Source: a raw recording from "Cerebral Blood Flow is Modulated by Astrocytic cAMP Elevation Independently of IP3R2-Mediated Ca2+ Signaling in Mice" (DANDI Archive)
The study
Astrocytes wrap the brain's blood vessels. The authors ask whether raising astrocyte cAMP changes vessel diameter, and whether that needs calcium release through the IP3 receptor type 2. In test mice, astrocytes express bPAC, a bacterial enzyme that makes cAMP under blue light.

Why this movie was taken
It is one of many recordings, from a control mouse (C57BL/6j, female, 10 weeks, ketamine-xylazine anaesthesia) in the comparison group for bPAC mice. What the controls express besides the indicator is not stated. Somatosensory cortex is seen from above with a one-photon macroscope. A red astrocyte calcium indicator brightens as calcium rises; vessels are dark and single cells are not resolved. Left: fluorescence. Right: smoothed change from the first 14 s, from -20% (black) through mid-grey (none) to +20% (white). Blue light is on from 14.2 to 15.2 s; the even flash then is light leaking into the camera. The clip is an excerpt (raw frames 255-704 of 1600, at 5 Hz), three averaged per frame, so 0.6 s per frame, 0 to 89.4 s. Scale is not recorded. Motion and bleaching are uncorrected; blood volume, movement and bleaching also alter brightness.

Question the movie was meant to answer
In a control mouse, does brightness over the cortex or vessels change after the blue-light pulse, and if so when and where?

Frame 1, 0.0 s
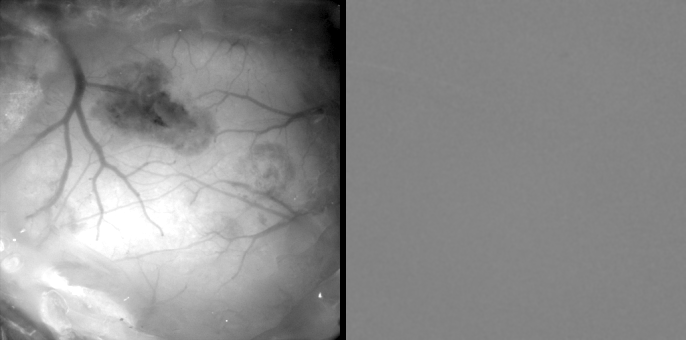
Astrocytes fill this cortex and press their endfeet against nearly every vessel, so they sit between neurons and blood supply. Here they carry a red calcium indicator whose summed glow makes the tissue bright, while blood absorbs light and leaves the pial vessels as dark, branching trees. From other work, astrocyte calcium rises largely when Gq-coupled receptors, such as those for noradrenaline, drive IP3 production and open IP3 receptor type 2 on the endoplasmic reticulum; endfeet can release signals that relax or constrict vascular muscle. The study asks whether cAMP also acts on vessels, and whether it needs that calcium store. This control mouse tests what the blue pulse does as a comparison for bPAC mice: without the enzyme, light should not make cAMP, though light alone can warm tissue, dilate vessels or alter some red indicators.

The cortex is now at rest, before the pulse. The change map is almost uniformly mid-grey, with no calcium wave or vessel-shaped change. Anaesthesia probably contributes, since xylazine suppresses noradrenaline release. The dark, mottled patch beside the large vessel is probably pooled blood, and the fainter ring-like patch may be another surface lesion, so signal there will be harder to interpret.

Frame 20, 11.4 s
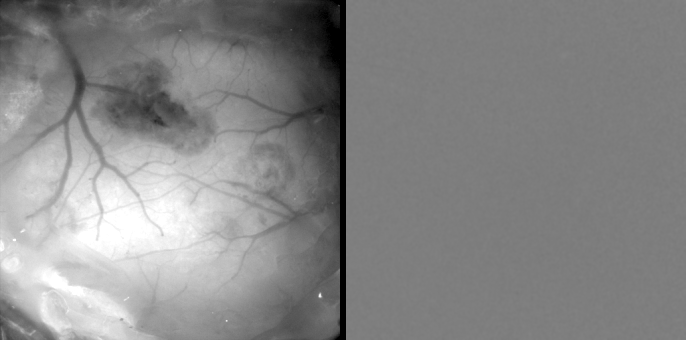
The astrocyte network stays quiet through the baseline: over 11 s no patch of cortex brightens, no calcium wave spreads, and no vessel outline appears in the change map, as one might if an artery widened or narrowed markedly. The map drifts from slightly above mid-grey to just below, falling about 1.4% over the central cortex but only 0.8-0.9% at the margins, while the large vessel stays within about 0.1% of the tissue beside it. Astrocyte calcium released through IP3 receptors would more likely rise in patches or as a surge over seconds, so this gentle decline, with only small wobbles shared across the field, is probably indicator bleaching, strongest where indicator and excitation are strongest. A small, widespread rise in blood volume or fall in resting calcium could look similar.

This matters for the test: the cortex enters the pulse on a downward slope that is already deeper centrally, so further dimming with that pattern afterwards need not be a response to blue light. A new pattern, or one following the vessels, would be more telling.

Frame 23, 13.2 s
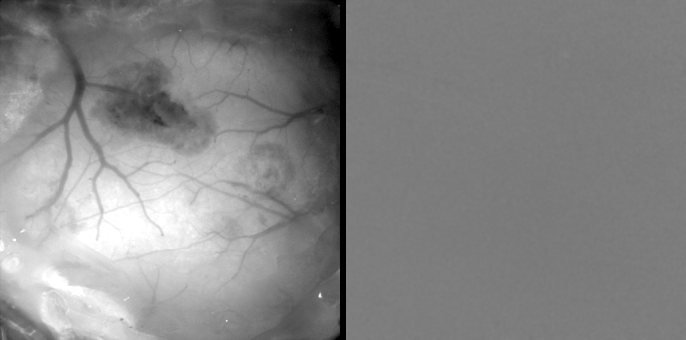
The astrocytes remain without any detectable shared calcium event, and the vessels show no obvious change in width, in the last second before the blue pulse. The change map stays almost featureless, at or barely below mid-grey, and any further dimming is too small to separate from frame-to-frame flicker. The cortex therefore meets the light with no surge or wave already under way that could later be mistaken for a response.

Quiet here means no coordinated activity. Each point sums light from many astrocyte bodies, fine processes and endfeet, probably through some depth of tissue, so brief calcium events in single processes, which in other work continue partly without IP3 receptor type 2, could average away unseen. Small changes in artery diameter could also be missed at this magnification.

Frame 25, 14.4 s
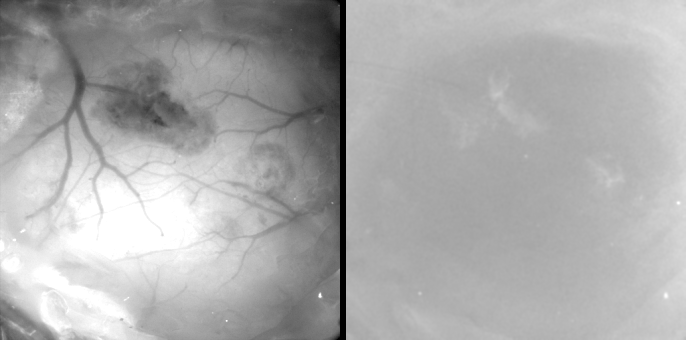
Blue light is now reaching the cortex, and the astrocytes' own response, if any, is hidden beneath it. A first rise of about 1% at 13.8 s, where the averaged images just catch light-on, is followed by the full step at 14.4 s: about 7.6% above the pre-pulse level over central cortex and roughly 10-13% toward the margins. Non-brain borders rise too, and no front spreads. The added light is also of broadly similar absolute strength over brain and border, so this is mainly leaked light rather than astrocyte calcium. Some red indicators, such as R-GECO1, also brighten directly under blue light (PMC3586699), which could add to the step in the tissue.

The extra-bright streaks lie within the dark patch and the ring-like lesion. They appear with the flash, so they are probably not local calcium release: damaged tissue may scatter or autofluoresce more, and added light is a larger fraction of a dim baseline. Most vessels barely stand out in the map, giving no sign of widening or narrowing.

Without bPAC, this light should not raise cAMP. Calcium or vascular effects would probably outlast the flash, so the frames after light-off are the real test.

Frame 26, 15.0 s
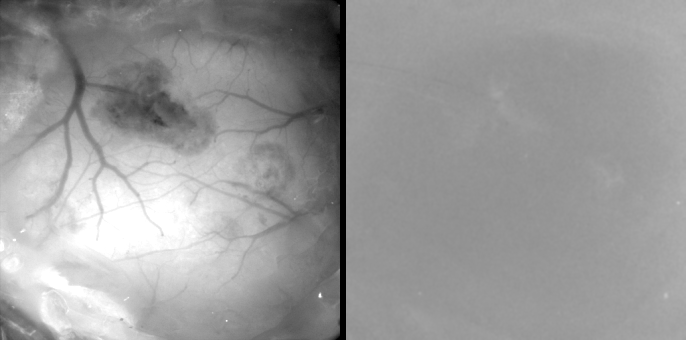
The astrocytes still show no response that can be separated from the blue light, and the way the flash is fading supports leakage. The change map falls everywhere at once, from about 6-7% to roughly 3% over central cortex, and the brighter margins and lesion streaks fade with it, keeping their shape. Light-off falls within the three images averaged here, so a partly lit average would give this intermediate level.

Astrocytes clear calcium by pumping it into the endoplasmic reticulum and out across the plasma membrane, which in other work usually takes seconds after a large rise. A drop this fast, shared by non-brain borders, is therefore unlikely to be calcium clearance. The fading lesion streaks likewise argue against sustained release from damaged tissue.

No vessel tree emerges in the map, so there is no sign of a marked diameter change, though arteries often need a second or more to react. A response of a percent or two could still hide under the remaining leak.

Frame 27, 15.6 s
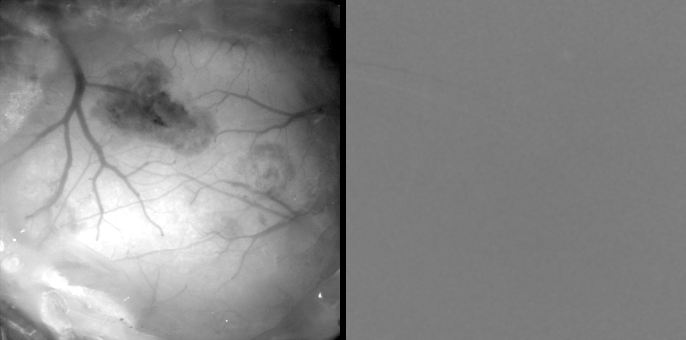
With the blue light off, the astrocytes are back at their pre-pulse signal, with no calcium rise left behind. The change map drops in one step from about 3% to just below mid-grey, within about 0.2% of the level expected from the earlier drift. The bright margins and the streaks in the dark patch and ring-like lesion vanish with it, so they followed the light rather than any lasting calcium release from damaged tissue. Any direct effect of blue light on the indicator has also faded to near nothing; in R-GECO1 such brightening halves in roughly 0.6-0.9 s (PMC3586699), so much of a 7% step made that way should still be present.

The vessels show no clear response yet: no branching tree emerges in the map. The faint dark-and-light line crossing the large vessel does not follow its branches and was already strengthening before the pulse. The brain itself does not shift detectably, so this is more likely an edge in the lighting or in the fluid or window above it than a vessel changing diameter.

This rules out only a large, immediate effect. Store release through IP3 receptors and relaxation of arterial muscle can both take seconds to develop, so a delayed response remains possible.

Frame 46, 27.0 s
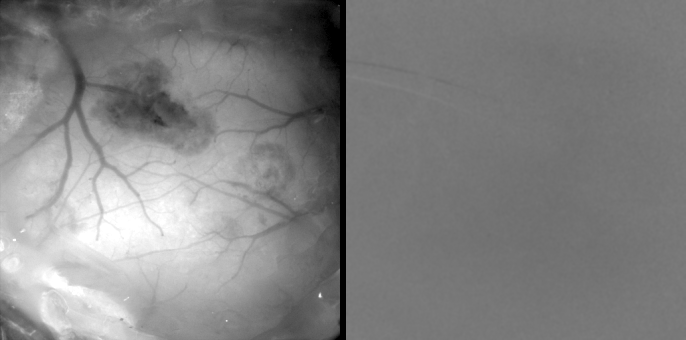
The astrocytes show no delayed calcium surge in the 12 s after the pulse. The interval is long enough: in a bPAC mouse from the same study, an equal pulse brightens central cortex by about 20% by 17.4 s and leaves about 4% by 27 s. Here no patch brightens and no wave spreads. The cortex dims to about 2% below baseline at roughly its pre-pulse pace and deepest in the same central region, so bleaching probably explains most of it; more blood in small vessels or lower resting calcium could add to it.

The vessels do change slightly. From about 17 s the large vessel's tree, and branches on the far side of the cortex, become lighter than the tissue beside them, by roughly 0.2-0.3% by 27 s, though widths stay within about 1%. The earlier drift left no such outline, so bleaching alone fits poorly. Blue light can itself dilate arterioles without raising astrocyte calcium (PMC5290324), but wider vessels should look darker. A little less blood, or less absorption by it, fits better. The timing allows a response to light, yet a 3 s pulse in this mouse and 1 s pulses in two other control mice gave no such early outline, so slow spontaneous change is at least as likely.

The paired arc keeps strengthening at its own steady pace and does not follow the vessels.

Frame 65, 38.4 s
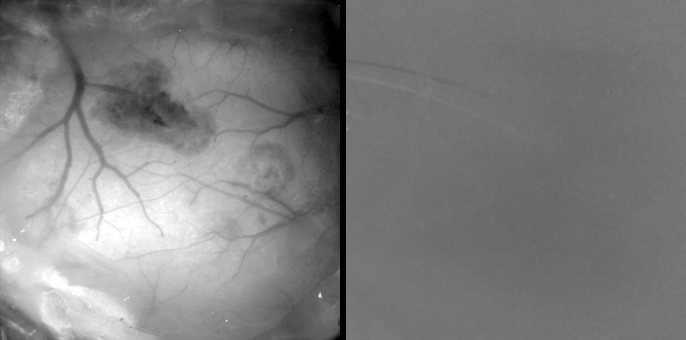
The astrocytes still show no calcium surge 23 s after the pulse; the cortex only keeps dimming, to about 3.4% below baseline in the central zone and a little less on the far side. The zone deepens gradually in place, with soft edges and no moving front, which fits continued bleaching under uneven light better than a pulse-driven event. More blood in small vessels or lower resting calcium remains possible.

The large vessel's branches gain a little more contrast until about 30 s, reaching roughly 0.3-0.4% lighter than the tissue around them, then hold level while the tissue goes on dimming. A difference made only by bleaching should have kept growing with the dimming, so part of it was probably a small, slow fall in the blood's light absorption; light over blood also contains less indicator to bleach. The branches keep their widths to within about 1%, so narrowing is not shown.

Between 31 and 38 s several thinner vessels that cross the tree also look slightly lighter, by about 0.1%, which is near the noise. The paired arc strengthens in place across the large vessel, still unlike a diameter change.

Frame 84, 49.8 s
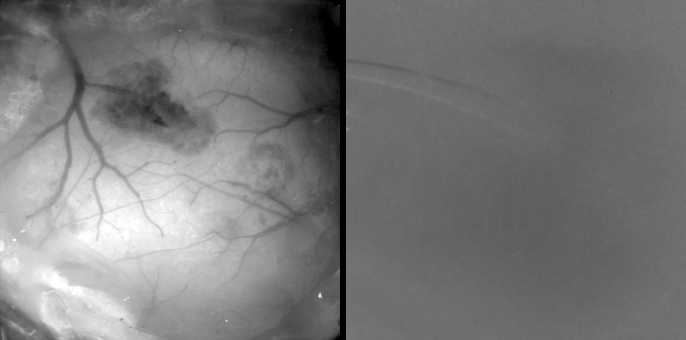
The astrocytes still show no calcium surge or wave 35 s after the pulse. The cortex only keeps dimming, to about 5% below baseline centrally, 4% on the far side and 2.5-3% toward the margins. The pace is steady and the soft edges stay in place, so cumulative bleaching under uneven light remains the likeliest cause; slowly rising blood volume or falling resting calcium could add to it.

The vessels now separate into two kinds of behaviour. The large vessel's tree stays lighter than the tissue, easing only slightly, to about 0.25%, between 45 and 50 s, although single frames make it look lost. The thinner vessels crossing it lose their slight lightness between about 39 and 46 s, a relative darkening of roughly 0.15% that the large tree does not share. Vessels are shadows in astrocyte fluorescence, so dilation should darken them (PMC11023696). These thin vessels are probably arterioles relaxing a little as their muscle tone drifts, while the large tree may be venous. No width change is visible, and the darkening comes too long after the flash to be tied to it.

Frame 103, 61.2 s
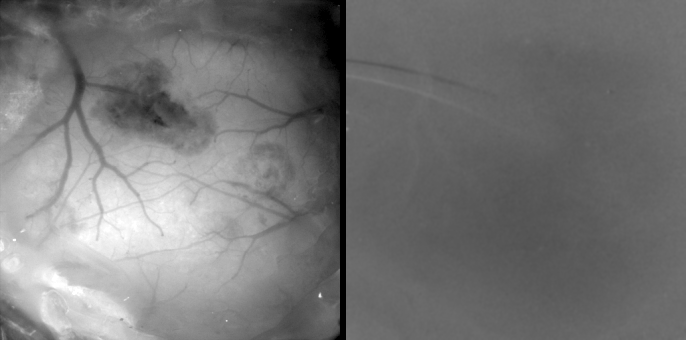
The astrocytes remain without a shared calcium surge 46 s after the pulse. The cortex keeps sinking, to about 6% below baseline centrally and 5% on the far side, with soft edges and no moving front. The far side pauses slightly around 60 s, staying 0.2-0.3% above its expected course, too little and too broad to call a calcium event. Bleaching still fits the overall decline best, with more blood in small vessels or lower resting calcium as possible additions.

The vessels give the clearest sign of active tone. From about 58 s the thin vessels that cross the large tree darken again, standing about 0.2% darker relative to their surroundings than at 31-38 s. In another recording of this mouse the same vessels darken in the same way, so they are a real set. Slow, spontaneous arteriolar dilation, or vasomotion, probably explains this, since it recurs over tens of seconds with no tie to the pulse. The large tree meanwhile grows lighter, to roughly 0.4-0.5%, and shows no clear width change, so it follows a different control: unequal bleaching, perhaps with slightly less blood absorption, would do.

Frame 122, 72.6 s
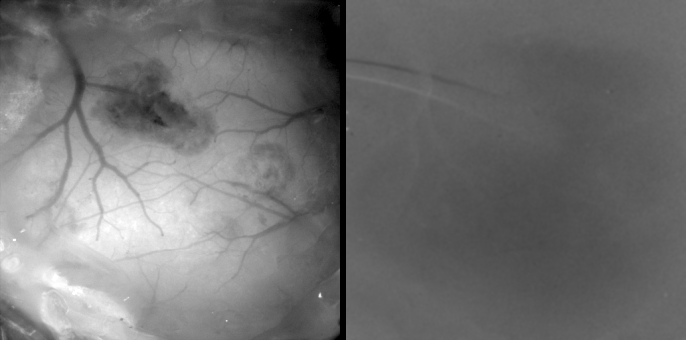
The astrocytes still show no shared calcium surge 57 s after the pulse, and the cortex keeps sinking, to about 7.7% below baseline centrally and 6% on the far side. A second part of this zone, in the tissue beyond the dark patch, now stands out more clearly, but it deepens in place without a front. The margins, which probably hold less indicator, dim less. Bleaching still fits best, though more blood in small vessels or lower resting calcium would also spare the margins.

The thin vessels recover: by 66-69 s they have regained about 0.15% of brightness relative to their surroundings, then dip slightly again. A darkening that reverses within several seconds fits arteriolar muscle relaxing and tightening again better than bleaching, which does not reverse so quickly.

The large vessel's lighter trunk and branches dip around 65-67 s, then from about 69 s are clearer than before. Much of this contrast now grows in step with the tissue's dimming, as unequal bleaching would make it, with a small reversible part on top. The branches keep their visible widths, so marked narrowing is not shown, and nothing in the timing points to the blue light.

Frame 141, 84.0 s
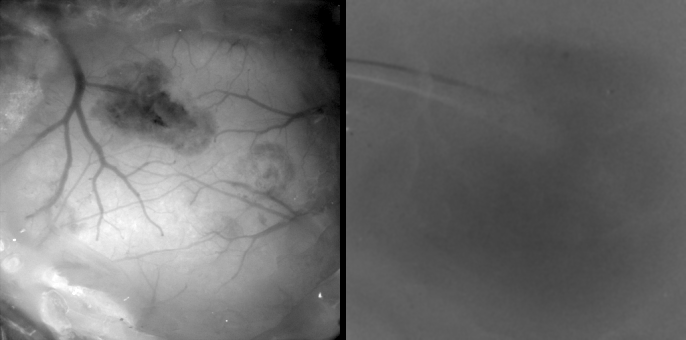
The astrocytes still produce no calcium surge or wave, now almost 69 s after the pulse. The cortex sinks further, to about 9% below baseline centrally, with its soft-edged zones deepening in place. The descent is briefly uneven: it levels off around 73-77 s, then the whole field drops within about 1.2 s, by 0.8-1% over central cortex and the large vessel's territory and 0.5% at the margins. Bleaching under constant light would not step like this. A small surge of blood volume, a lighting flicker or slight focus change could, and its strength over well-supplied cortex favours blood somewhat. Otherwise the pace stays near that of the drift before the light, so the pulse is not needed to explain it.

The tissue under the dark patch now stands out as a less dimmed band between the two zones. Damaged or blood-covered tissue probably contributes less indicator fluorescence to bleach, although poorly perfused tissue would also escape a rise in blood volume.

The large vessel's branches remain lighter throughout, with small dips near 76 and 80 s and without visible width change. Such quick wavering is close to the noise, so it is not evidence of separate vascular events.

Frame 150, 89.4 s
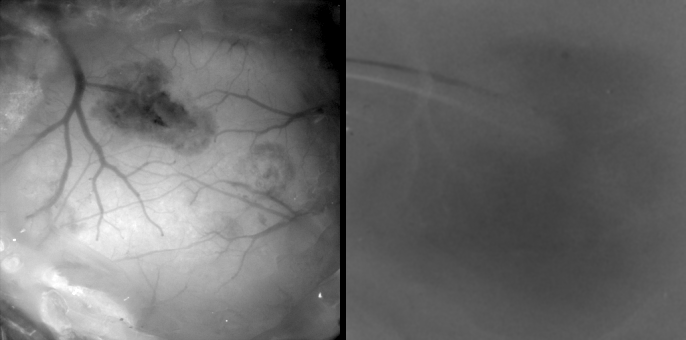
The astrocytes end the recording without a shared calcium surge or wave, 74 s after the pulse. The cortex settles only slightly deeper, to about 9.5% below baseline centrally, 7.7% on the far side and about half the central value at the margins, its soft-edged pattern still in place. Bleaching remains the likeliest cause, though a slow rise in blood volume or fall in resting calcium cannot be excluded.

The large vessel's tree and the far-side branches stay less dimmed than the tissue beside them, by roughly 0.5-0.7%, dipping slightly near 87 s. Their measured widths end only 1-2% below the start, having crept down gradually, which is too little to separate from the changing background light. Neither marks a late vascular response.

In this control, then, the only large change timed to the blue light is the flash itself, gone by 15.6 s. The faint lightening of the vessel tree that began about 2 s after light-off is the one candidate response, but it is a few tenths of a percent and is not reproduced by a longer pulse in this mouse. The astrocyte quiet fits cortex without light-driven cAMP production, but small endfoot signals could have gone undetected, and one control recording cannot test the role of cAMP or IP3 receptor type 2.

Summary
Astrocytes contact neurons and wrap vessels with endfeet, where calcium released from internal stores can prompt signals that relax or constrict vascular muscle. Here their pooled calcium signal, together with vessel outlines, was followed in an anaesthetised control mouse. From 0 to 13.2 s the cortex was quiet, dimming slightly and already fastest centrally. At 14.4 s the blue pulse raised the whole map, about 7.6% centrally and 10-13% at the margins, including non-brain borders, so this was mainly leaked light. It had roughly halved by 15.0 s and was gone by 15.6 s. No calcium surge or wave followed through 89.4 s; in a bPAC mouse from the same study, central cortex brightened about 20% within 3 s. The cortex instead dimmed steadily, to 9.5% below baseline centrally and about half that at the margins, probably mostly from bleaching; rising blood volume or falling resting calcium could contribute. From about 17 s the large vessel's tree became slightly lighter than nearby tissue, about 0.3% by 30 s, then level, then 0.5-0.7% by the end. Thinner vessels crossing it darkened and recovered by 0.15-0.2%, most clearly around 58-63 s.

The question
Brightness changes with the pulse at 14.4 and 15.0 s, over cortex, vessels and borders together, and returns to its pre-pulse level by 15.6 s. Over cortex I see no later change that can be tied to the light: the tissue only dims, continuing the pace and pattern present before the pulse. Over vessels there is one small candidate, the lightening that starts about 2 s after light-off without a clear width change. Another 1 s recording of this mouse shows a fainter version on a less steady baseline, but a 3 s pulse in this mouse and 1 s pulses in two other control mice do not, so a link to light is unproven. The movie answers partly. It argues against a large, widespread calcium or vascular response, but not against endfoot signals, diameter changes of a percent or two, a response hidden by the flash, or a slow one blended into the drift. It cannot test cAMP or IP3 receptor type 2.

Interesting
First, the astrocytes show no shared calcium event for 89 s. Anaesthesia may be holding noradrenaline release low, though pooled signal could hide local events; I am moderately confident in the quiet, less in its cause. Imaging the same mouse awake, or reversing xylazine with atipamezole, would test this.

Second, thin vessels and the large tree behave differently. The thin set darkens between 39 and 46 s, again around 58-63 s, and recovers by 66-69 s, while the tree does not follow. The thin vessels are probably arterioles showing spontaneous vasomotion, and the tree, perhaps venous, mostly bleaches less than tissue. I am fairly confident in the difference, less in vessel identity. Two-photon diameter measurements with artery labelling, and a calcium-insensitive fluorophore, would test it.

Third, the dark patch, probably pooled blood, dims less than the zones on either side. It may contain less indicator, or injured, poorly perfused tissue whose astrocytes could be reactive. I am fairly sure of the difference, unsure of the cause. Perfusion imaging, then GFAP and blood-product staining, would test it.

